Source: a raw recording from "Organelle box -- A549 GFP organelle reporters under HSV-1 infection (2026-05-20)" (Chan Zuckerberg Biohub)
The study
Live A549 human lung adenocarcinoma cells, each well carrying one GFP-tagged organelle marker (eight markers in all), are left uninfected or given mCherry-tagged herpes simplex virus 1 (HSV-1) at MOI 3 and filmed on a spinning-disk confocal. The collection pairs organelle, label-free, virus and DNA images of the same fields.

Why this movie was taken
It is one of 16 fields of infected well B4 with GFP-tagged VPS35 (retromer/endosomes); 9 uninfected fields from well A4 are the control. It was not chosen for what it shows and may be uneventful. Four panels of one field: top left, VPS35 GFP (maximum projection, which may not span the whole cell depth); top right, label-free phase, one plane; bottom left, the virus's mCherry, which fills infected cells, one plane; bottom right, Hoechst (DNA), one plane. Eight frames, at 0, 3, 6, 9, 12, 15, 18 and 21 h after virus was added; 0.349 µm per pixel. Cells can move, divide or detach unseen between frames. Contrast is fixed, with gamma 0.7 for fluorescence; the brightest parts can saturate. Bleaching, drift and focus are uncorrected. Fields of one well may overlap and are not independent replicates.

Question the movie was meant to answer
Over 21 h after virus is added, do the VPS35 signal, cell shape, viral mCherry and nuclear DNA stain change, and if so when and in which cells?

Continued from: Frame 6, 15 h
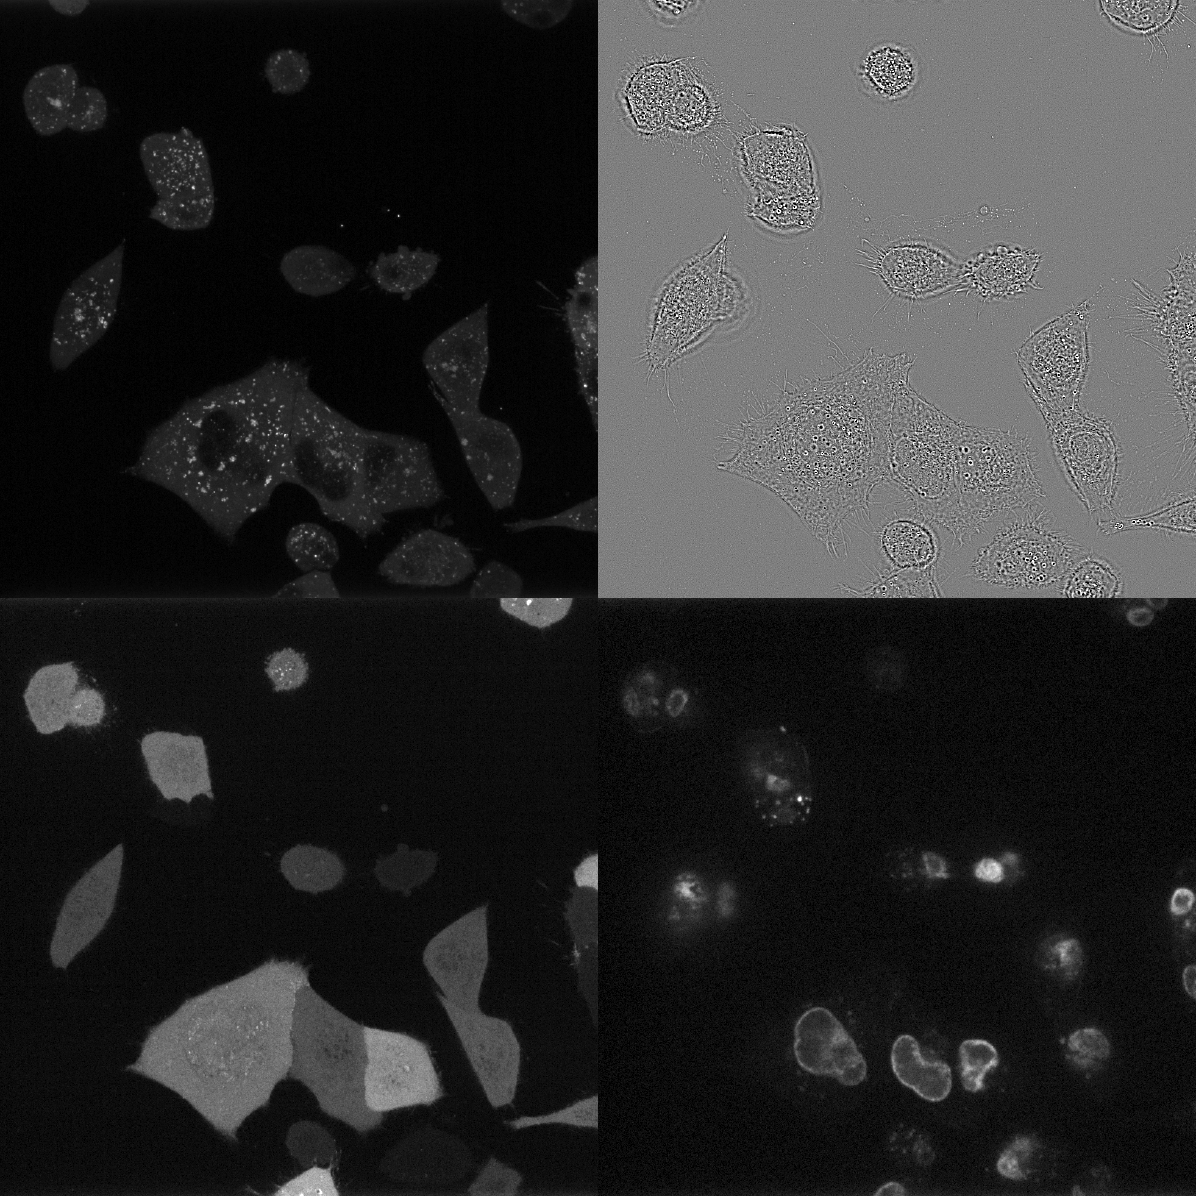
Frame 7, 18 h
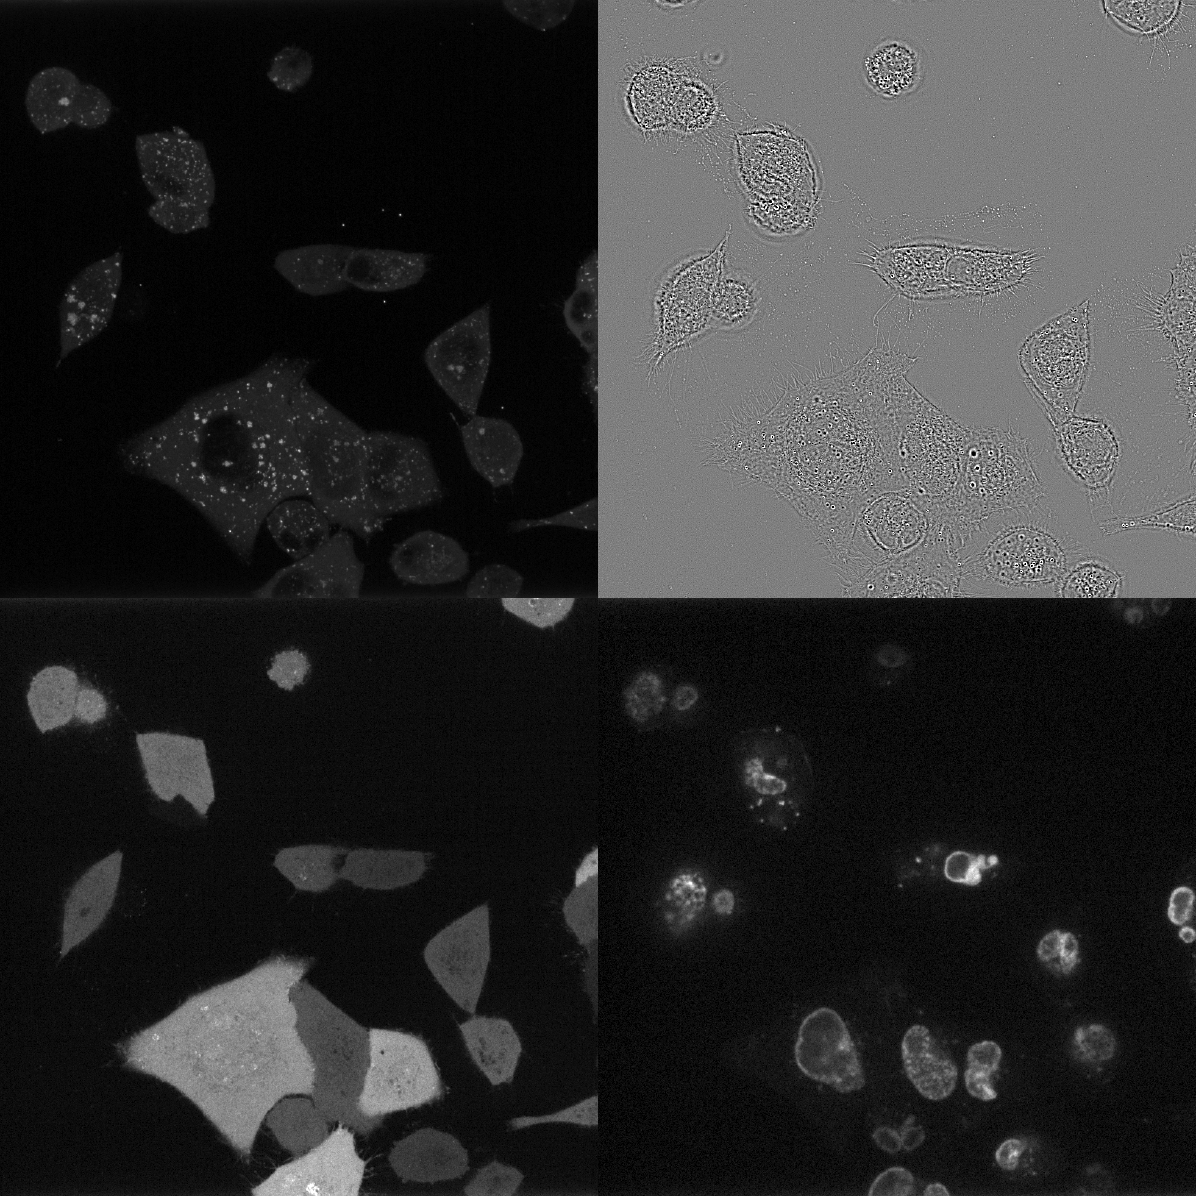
Viral expression has now caught up in the latest starters. mCherry rises clearly in the lower round cell, the flatter cell beside it, the right-edge cell and the bridged partner, while the large cell brightens further. The compact pair's partner remains nearly dark despite its strongly positive neighbour, so contact alone does not guarantee expression.

The bridged partner has lost its blebs, re-spread against its sister and gained a swollen, hollow nucleus with a Hoechst rim. My suggestion of early death at 15 h was therefore premature; its contraction was reversible. The right-hand pair instead contracts, leaving only a narrow connection. The large cell's neighbour now has speckled rather than hollow chromatin, either real redistribution or a different optical plane.

VPS35 gathers into fewer, larger bodies in the narrow left cell and coarser puncta around the large cell's nucleus, probably swollen or clustered endosomes. The upper compact cell keeps small puncta despite strong mCherry, so this coarsening does not follow reporter level.

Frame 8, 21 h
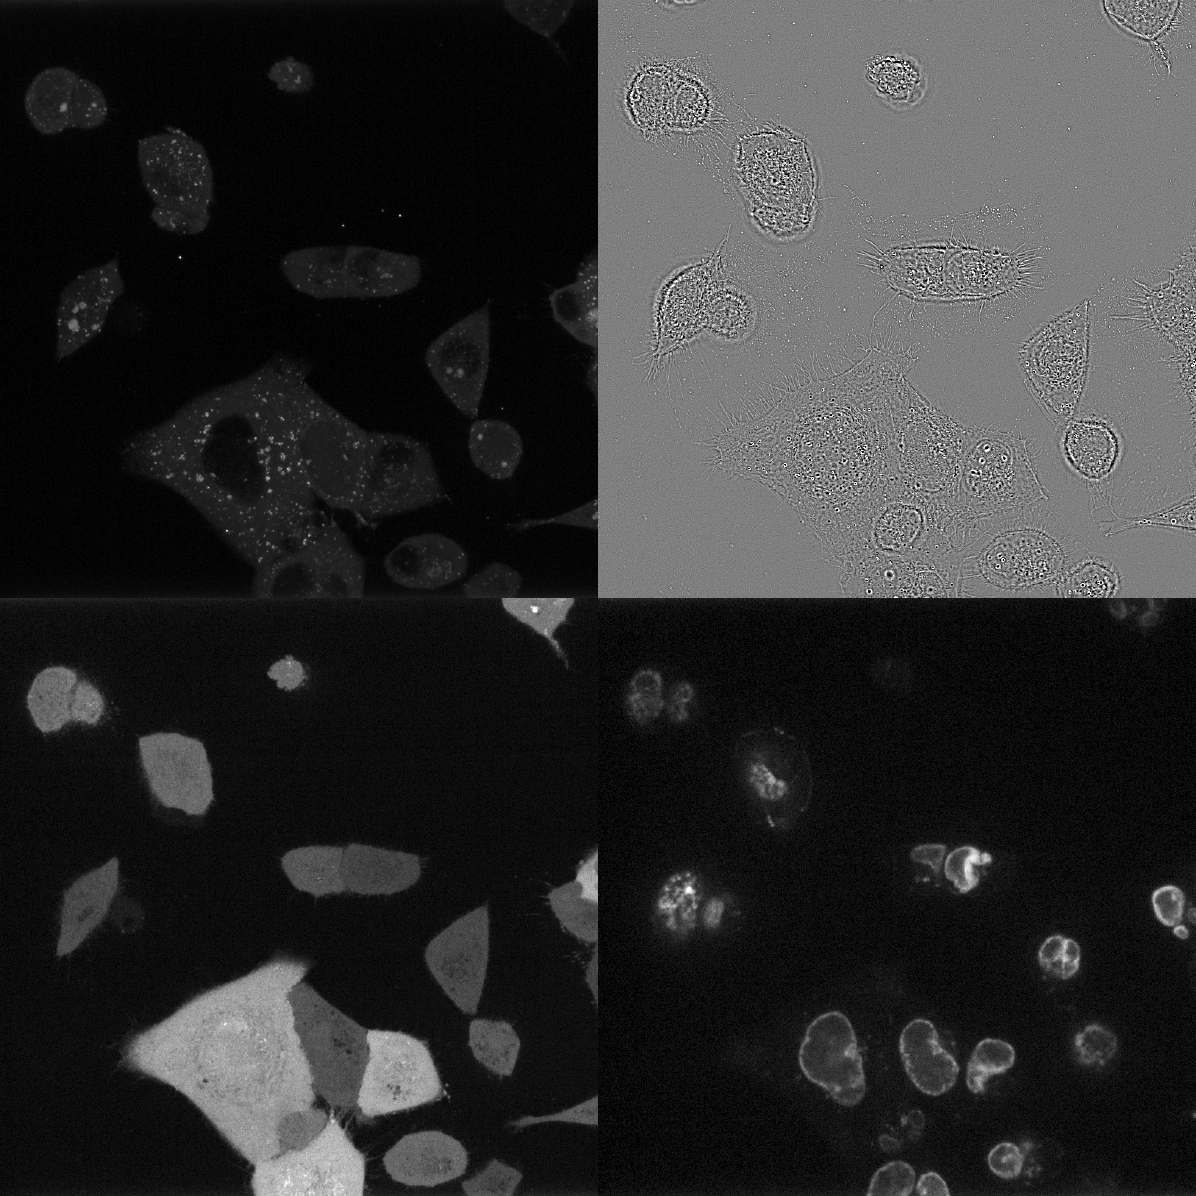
Viral expression is now levelling off in many strongly positive cells, while the last stragglers still climb. mCherry barely changes in the upper-left pair and the bright cell at the free end of the lower island, rises by about a fifth in the large cell, and more than doubles in the lower oval cell. The rounded low-GFP cell becomes clearly, though faintly, positive for the first time, so it rounded hours before detectable reporter. The upper compact cell's partner stays nearly dark.

The bridged pair closes its gap, yet the mCherry step between them remains, again arguing against fusion. The dim cell in the lower island now has a hollow, rimmed nucleus instead of the speckled one at 18 h; chromatin displacement or a changed optical plane could explain this. The isolated round cell shrinks and becomes irregular, suggesting degeneration or detachment.

VPS35 remains punctate, with a few large bodies in the narrow left cell and the upper cell of the right-hand pair but many separate puncta in the large cell. Dark, mCherry-excluding spots multiply in the lower island's bright end cell, probably vacuoles. Retromer still marks endosomes, but puncta are now about half as dense as at 0 h, whereas uninfected fields keep theirs, so the loss probably accompanies infection and is not just bleaching.

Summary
VPS35-bearing retromer cycles between the cytosol and endosomes, where it rescues receptors from lysosomes. HSV-1 uses the nucleus to express genes and copy DNA, and from other work takes its envelope from recycling endocytic membranes [PMC8262985]. At 0 h the cells formed flat islands with abundant VPS35 puncta and textured nuclei. They contracted and separated between 0 and 9 h, often before detectable mCherry, and the area they cover halved. Viral expression was clear in a minority at 6 h, rose steeply by 9–12 h, and reached almost every visible cell by 21 h, from slow primary infection, spread or both. Chromatin thinned inside many positive nuclei and formed Hoechst rims, clearest from 12 h, probably because replication compartments displaced it, as described elsewhere [PMC6832731]. Some contracted cells re-spread: the large cell by 12 h and the bridged partner by 18 h. VPS35 stayed punctate throughout, but puncta became sparser overall, with fewer, larger bodies in some cells and many separate puncta in others.

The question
Yes for all four, with limits. Viral mCherry is the clearest change: absent at 0 h, barely detectable in two cells at 3 h, weak at 6 h, strong in many cells at 12 h and nearly universal at 21 h, with staggered onsets; uninfected fields show none. Nuclear DNA stain changes in many positive cells, most convincingly the large cell and its neighbours at 12–21 h. Uninfected nuclei also dim but stay textured, so the hollow rims, not the dimming, are the viral sign; single-plane focus limits other nuclei. Cell shape changes at 0–9 h, without tracking mCherry cell by cell and sometimes reversing. Three uninfected fields instead spread and close their gaps, so retraction belongs to the infected well. VPS35 haze dims by about half, against a fifth to a third in uninfected fields, so bleaching explains only part. Puncta density also halves, while uninfected cells keep theirs. Contraction, cell height and viral shutoff of host genes could contribute. Each condition is one well.

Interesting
1. The large cell's dimmer neighbour has an equally hollow, rimmed nucleus at 15 and 21 h. Nuclear remodelling may therefore not scale with reporter output. I am fairly confident of the mismatch, not its cause; image ICP8 compartments and count viral genomes per cell.

2. That neighbour's nucleus is a single oval at 0–6 h, two-lobed at 9–12 h, a single bean at 15 h and oval at 21 h, while the large cell's nucleus gains about a quarter in outline area from 12 to 21 h. Infected Vero nuclei also enlarge by 12 h [PMC6832731]. Replication compartments may swell and unfold the nucleus, or the lobes may have joined. Confidence is moderate; test with z-stacks, a lamina marker and a viral polymerase inhibitor.

3. The nearly dark partner in the upper compact pair seems to carry the cytoplasmic Hoechst specks present since 0 h. Cytosolic DNA might have primed antiviral defence, or the cell may simply be unhealthy. Confidence is low: tracking is uncertain, and similar specks surround some uninfected nuclei and lie beside a positive bridged one. Stain for DNA, cGAS and interferon-induced proteins, then compare infection across many speck-bearing cells.

